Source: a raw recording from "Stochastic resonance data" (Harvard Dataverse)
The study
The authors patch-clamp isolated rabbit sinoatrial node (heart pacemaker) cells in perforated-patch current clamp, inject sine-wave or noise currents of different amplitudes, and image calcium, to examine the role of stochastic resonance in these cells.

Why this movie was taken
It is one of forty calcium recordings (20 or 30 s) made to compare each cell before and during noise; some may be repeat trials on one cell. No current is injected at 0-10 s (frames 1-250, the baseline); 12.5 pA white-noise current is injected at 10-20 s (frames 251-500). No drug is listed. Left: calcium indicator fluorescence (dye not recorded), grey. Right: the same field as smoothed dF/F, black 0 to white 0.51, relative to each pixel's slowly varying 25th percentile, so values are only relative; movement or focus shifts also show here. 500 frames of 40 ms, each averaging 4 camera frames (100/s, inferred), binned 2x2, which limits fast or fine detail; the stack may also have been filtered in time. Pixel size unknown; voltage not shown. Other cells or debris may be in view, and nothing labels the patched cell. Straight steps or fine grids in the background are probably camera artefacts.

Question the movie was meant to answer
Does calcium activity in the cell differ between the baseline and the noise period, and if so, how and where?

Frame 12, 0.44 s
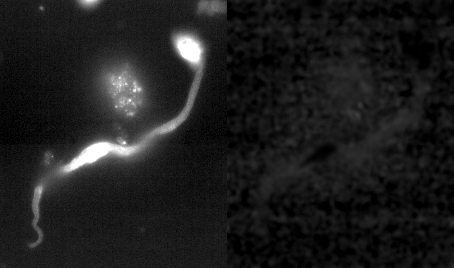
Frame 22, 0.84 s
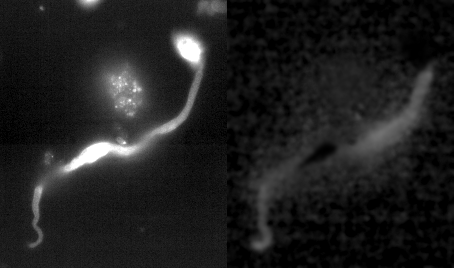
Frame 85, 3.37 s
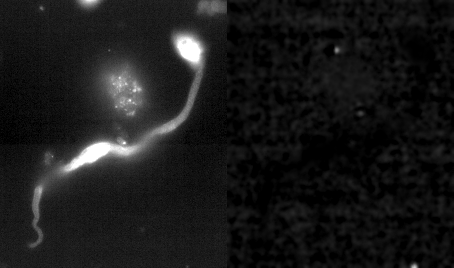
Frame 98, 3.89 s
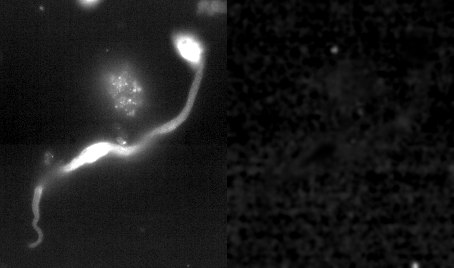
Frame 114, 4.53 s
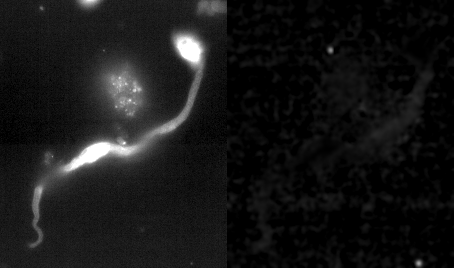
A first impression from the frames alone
Every long interval contains a failed calcium rise and no short one clearly does, so long pauses may be skipped beats. Seen and measured in the notes: failed rises peak near 3.0, 6.8, 11.34 and 18.68 s, and lie in the four longest intervals (about 3.4, 4.0, 2.8 and 2.1 s). The four intervals without a clear failed rise cluster at about 1.5-1.8 s. The next foot follows each failed peak after about 0.9, 1.1, 1.0 and 0.7 s. Inference: the cell may have an intrinsic cycle near 1.5-1.8 s, and a failed attempt partly resets diastole instead of producing a beat. Noise would then act mainly by changing how often attempts fail, not by changing a continuous rate. Caveats: a longer window has more time to contain a small event, the 3.0 s rise is very weak, and only eight intervals exist.

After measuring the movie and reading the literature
Failed calcium rises accompany this pacemaker cell's pauses
In one slow, irregular heart pacemaker cell, each of the four longest of eight pauses held one faint calcium rise that died away about a second before the next beat, but short pauses leave almost no time to see such a rise, so it is not shown that long pauses are skipped beats.

A slow, irregular sinoatrial cell fired nine times in 20 s. I remeasured its calcium from unsaturated pixels after background subtraction. The first reader's events are real. Four small rises, about 4-7% of a beat, peak at 3.08, 6.80, 11.32 and 18.68 s. They are 2.4-4.6 times the largest off-cell fluctuation away from beats, and recur in both halves of the cell's pixels. One lies in each of the four longest of eight intervals; the four shortest contain nothing above 0.002 dF/F. Each covers most of the cell almost at once, so a subthreshold depolarisation is the likeliest cause. That is inference, since no voltage is supplied. Two of four precede the injected current, so the cell can make them unaided.

The claim that long pauses are skipped beats does not pass the tests available. None of the four rises falls in the first 1.3 s after a beat, the only stretch observable in every interval, and artificial rises put into short intervals were mostly not recovered. An attempt that fires ends its interval, and one that fails must be followed by recovery, so failed attempts belong in long intervals by construction. Scattering four events uniformly gives one in each of the four longest with P 0.02-0.04, but P 0.25 once a 0.7 s recovery is required. Two rises in noise come 1.76 and 1.36 s after a beat, near a 1.5-1.8 s cycle; the two baseline rises, at 2.60 and 2.88 s, are far too late. Lags to the next beat (0.72-1.16 s) are somewhat tighter than chance (P 0.02-0.04, n=4). Rises number two in baseline and two in noise, too few to say that noise changes failure.

Of five other movies, one (593) resembles the pattern: 0 of 3 short and 4 of 4 longer intervals hold a rise. There the rises are regional and the time to the next beat ranges from about 1.0 to 4.4 s, against a fixed reset. In 604 the only rise above threshold lies in a short interval. Recordings 574, 577 and 586 cannot test it.

The source paper describes subthreshold oscillations in dormant cells and better rhythm in slow cells, but the passages read do not tie failed rises to intervals. Failed attempts with prolonged cycles are published for rabbit sinoatrial cells under adenosine (PMC9730041). What remains is one more example, with no listed drug. The deposited voltage would decide whether these are failed depolarisations.

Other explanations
1. Exposure and definition: about 75% likely to be enough to explain why only long intervals hold rises. An attempt that fires ends its interval and counts as a beat; one that fails must be followed by recovery, so its interval is necessarily long. With a 0.7 s recovery before the next beat and spacing between failures, the chance of one in each of the four longest is 0.25, and of none in short intervals 0.86-1.0. Without those limits the figures are 0.02-0.04 and 0.34-0.83. The recovery times are chosen from the data, so these P values are a range, not a test result.

2. Local calcium release without a failed depolarisation: about 20%. For: largest signal in the mid-right part; in 593 small events are centred on one spot (middle segment up to 0.23 dF/F against about 0.03-0.1 at the ends). Against: near-synchrony over the cell in 589.

3. Injected current driving the rises: excluded for 3.08 and 6.80 s; possible for 11.32 and 18.68 s. Not testable without the current trace.

4. Movement, lamp flicker, debris, camera or processing artefact: under 5%. No matching off-cell peaks, and split halves agree. Averaging four frames, spatial binning and any temporal filtering could round or weaken a rise and hide travel along the cell, but could not create isolated rises seconds away from a beat. The right panel's 25th-percentile baseline and clipping at zero were avoided by using the left panel; my own sliding baseline shifts slowly and does not make these peaks.

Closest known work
Nearest: PMC9730041 (opened by keyword passages). Single rabbit SAN cells under adenosine; local releases fail to synchronise, giving a 'missed attempt' or 'failed AP attempt' (Figure 7D) with longer, more variable cycles. Same: failed calcium attempt and a prolonged cycle in the same cell type. Different: adenosine, local release ensembles; no tally per interval in the passages read. What is left as new is one more example, in a slow cell with no listed drug, with whole-cell rises timed against eight intervals.

PMC3695077 (opened by passages): late, poorly synchronised diastolic calcium release in long cycles. Different: graded delay, and the long cycle is flat and not a rise that fails.

PMC13174630 (source, opened): subthreshold coupled oscillations in dormant cells.

PMC4337365 (opened by passages): review of SAN pauses; no failed rise in the passages read. PMC8063038, PMC8997967 and PMC5612473: abstracts only.

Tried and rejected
Artefact: rejected by off-cell regions, split halves and maps. Fixed 1.5-1.8 s cycle in baseline: not supported. Tiny bumps at 2.36, 5.88 and 10.80 s (0.001-0.004) as a growing oscillation: maps are not cell-specific enough, and an off-cell region has a larger bump at 10.8 s (0.0056). Undershoot as a sign of reset: inconsistent (higher after the 3.08 s rise, lower by 0.003-0.007 after the others). Common rhythm of small events in 593: one pause of three. A claim that noise lowers the failure fraction: 2 rises in baseline against 2 in noise, beside 4 and 5 beats, too few to test.

